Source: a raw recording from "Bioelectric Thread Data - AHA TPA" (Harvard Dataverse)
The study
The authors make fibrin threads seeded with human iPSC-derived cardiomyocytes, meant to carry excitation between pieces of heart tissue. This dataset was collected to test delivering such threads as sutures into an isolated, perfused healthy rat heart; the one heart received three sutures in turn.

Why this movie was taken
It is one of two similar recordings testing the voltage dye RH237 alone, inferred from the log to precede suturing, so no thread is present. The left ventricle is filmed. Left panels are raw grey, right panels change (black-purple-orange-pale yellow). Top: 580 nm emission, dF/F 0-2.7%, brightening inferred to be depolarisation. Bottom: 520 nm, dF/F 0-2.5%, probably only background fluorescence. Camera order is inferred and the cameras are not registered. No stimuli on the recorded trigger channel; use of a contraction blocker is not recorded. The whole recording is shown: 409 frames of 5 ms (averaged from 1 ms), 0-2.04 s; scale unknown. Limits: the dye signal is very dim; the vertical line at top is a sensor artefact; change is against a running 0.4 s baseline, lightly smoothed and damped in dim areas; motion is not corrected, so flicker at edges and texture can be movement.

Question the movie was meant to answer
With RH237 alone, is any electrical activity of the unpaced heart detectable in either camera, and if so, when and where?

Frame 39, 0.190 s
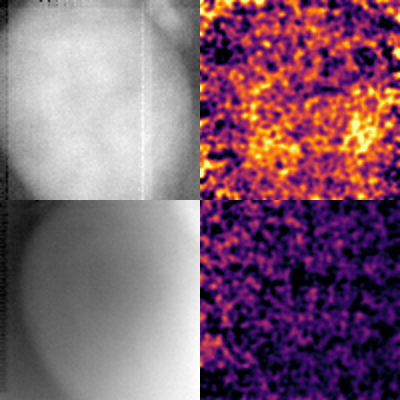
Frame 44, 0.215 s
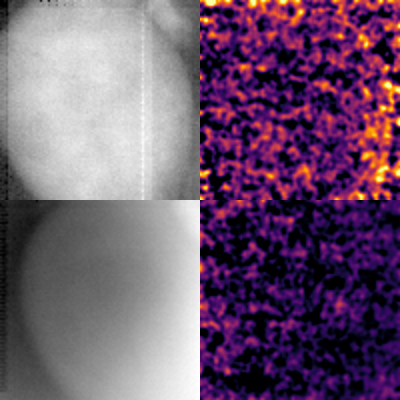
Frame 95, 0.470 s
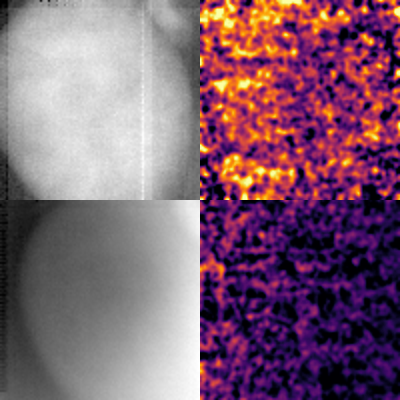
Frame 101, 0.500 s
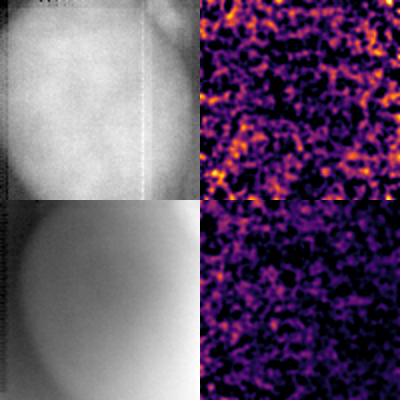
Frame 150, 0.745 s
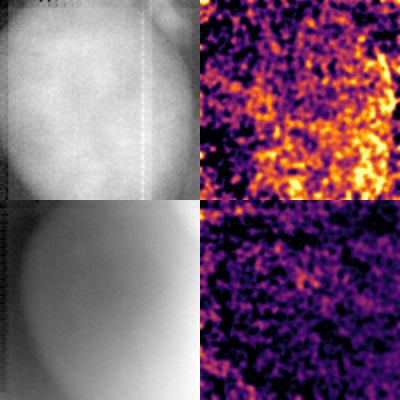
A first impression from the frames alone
A dim voltage dye appears to show AV delay: the neighbouring tissue rises about 40-45 ms before all seven ventricular activations. Seen: the neighbouring tissue brightens briefly at 580 nm near 0.150, 0.425, 0.700, 0.985, 1.265, 1.545 and 1.815 s while the ventricle is at speckle level. The ventricular wall follows each time, about 35-45 ms later. Established: atrial myocytes fire first and the AV node holds the impulse for tens of ms. Inference: these are intrinsic supraventricular beats with one-to-one conduction. A light fluctuation cannot give two tissues a fixed delay. Single atrial rises are close to noise and the tissue's identity is not certain, so the repetition is the evidence.

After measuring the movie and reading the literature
Dim dye shows atrium firing before the ventricle
Averaged over seven heartbeats, a small piece of tissue beside the left ventricle of this isolated rat heart brightens about 40-45 milliseconds before the ventricle fires, even with a very dim voltage dye, as expected if it is an atrium driving the ventricle.

Not tested first: no atrial electrode, ECG, nodal drug or 1 ms data were available. The order and delay of two tissues are seen; that one is an atrial appendage, that the AV node sets the delay, and that the sinus node drives the beat are inferred.

A normal beat starts in the atria, is held for tens of milliseconds at the AV node, then reaches the ventricles (established). The first reader proposed that this is visible in a nearly dark dye test. In the main movie the left ventricle activates seven times. The tissue in the upper-right corner, averaged on those beats, rises 2.3% at -40 ms while the ventricle is flat; half-rise to half-rise the delay is about 43 ms. Random alignments almost never do this (P=0.0002 or less), no other patch exceeds z=2.0 against 6.5, and rigid, affine and regression controls for motion leave it in place. Beat by beat, six of seven stand out; the rise at 0.425 s does not, and one comparable event at 0.035 s belongs to no beat.

The same heart repeats it. In the sister test -000 the average peaks at -45 ms; rigid correction weakened it (P=0.12), but affine correction and regression on motion keep it. With brighter dyes the neighbour spikes before 7 of 7 ventricular beats in -003 (54.8 ms), 7 of 7 in -004 (47.2 ms) and 11 of 11 in -007 (38.3 ms). -010 shows no early region in 21 beats, but the atrium seems out of view and frames are 16 ms.

Direction: if the previous ventricular beat drove the atrium backwards, that interval should be the steady one. It is the more variable one in -003 (SD 4.1 vs 0.2 ms) and -004 (7.3 vs 1.4 ms), and undecided in -007 (2.1 vs 1.8 ms). The neighbour's signal is also much briefer than the ventricle's, as expected of rat atrium. These favour conducted supraventricular beats, probability 0.94, in this one heart.

Display processing is not the cause: the raw panel was used, frame averaging cannot separate tissues by 40 ms, and beat averaging was checked against shuffles.

The record does not report it. The nearest opened paper, PMC3984226, measured this interval by electrode in RH237-stained rat hearts; PMC6876868 filmed both chambers with RH237 in the retrograde direction. What remains is a quality check: the unpaced heart was conducting one to one, and averaging RH237 at 580 nm shows it. Delays differ between recordings, but site, stain and rate changed together.

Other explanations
1. Motion or swing: 0.02. The main movie survives rigid, affine and regression controls; -000 failed rigid correction (P=0.12) but passes affine correction and regression (P=0.0002-0.025 over all lags). The bright-dye movies were not motion corrected, but their spikes last 1-2 frames and appear only in this tissue.
2. Noise picked by eye: under 0.01 for the average (shuffles, replication); it does apply to beat 2.
3. Scattered ventricular light: under 0.01, since the rise precedes the ventricle; a small later bump in the neighbour at ventricular time probably is scatter.
4. Retrograde activation from the previous ventricular beat: 0.01-0.02. It would need 215-275 ms in -003 and -004, where that interval is the more variable one; -007 (355-361 ms) does not discriminate.
5. Another ventricular region firing early: 0.02; a 38-55 ms lead with a far briefer signal is unlike the rest of the ventricle.
6. Within the favoured reading, an ectopic atrial or junctional focus instead of the sinus node: not excluded, origin out of view.

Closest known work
Nearest: PMC3984226 (opened). Excised rat hearts stained with RH237; atrium-to-ventricle activation interval in sinus rhythm. Same species, dye and quantity. Differs: AV delay was taken from right-atrial and ventricular electrodes, and the optical mapping was done with pacing and at long wavelength.
PMC6876868 (opened): Langendorff rat heart, RH237; Video S1 shows a paced ventricular wave, a slight delay, then retrograde atrial conduction. Same optical view of both chambers; opposite direction, paced.
PMC10154624 (opened): opened rabbit hearts, di-4-ANEPPS, 100x100 camera; atrial, nodal and ventricular upstrokes imaged, over 40 ms between atrium and AV node. Different species and preparation.
PMC8417781 (opened, passages only): low-cost mapping system with a left atrium label; no AV delay in the passages read.
What is left as new: only that the ordinary delay can be recovered by averaging from this dim 580 nm dye test; no new biology.

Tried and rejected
Single-beat detection as proof in the main movie: 6 of 7, beat 2 fails. Rigid motion correction of -000: P=0.12; replaced by affine correction and regression, which pass, though weaker in the larger region (P up to 0.025). Patch map of -000: neighbour only z=2.1 against 1.8. Direction test in -007: inconclusive. -010 after the StopPump log entry: no atrium in view, so no test of AV slowing. Delay differences between movies as a dye or rate effect: confounded. Sub-frame times are interpolated. Could processing have made it? The result is from the raw panel, not the change panel, whose running baseline and smoothing were not used; 5 ms averaging can blur but not shift two tissues apart by 40 ms; beat averaging was tested against shuffles; other patches got the same treatment.

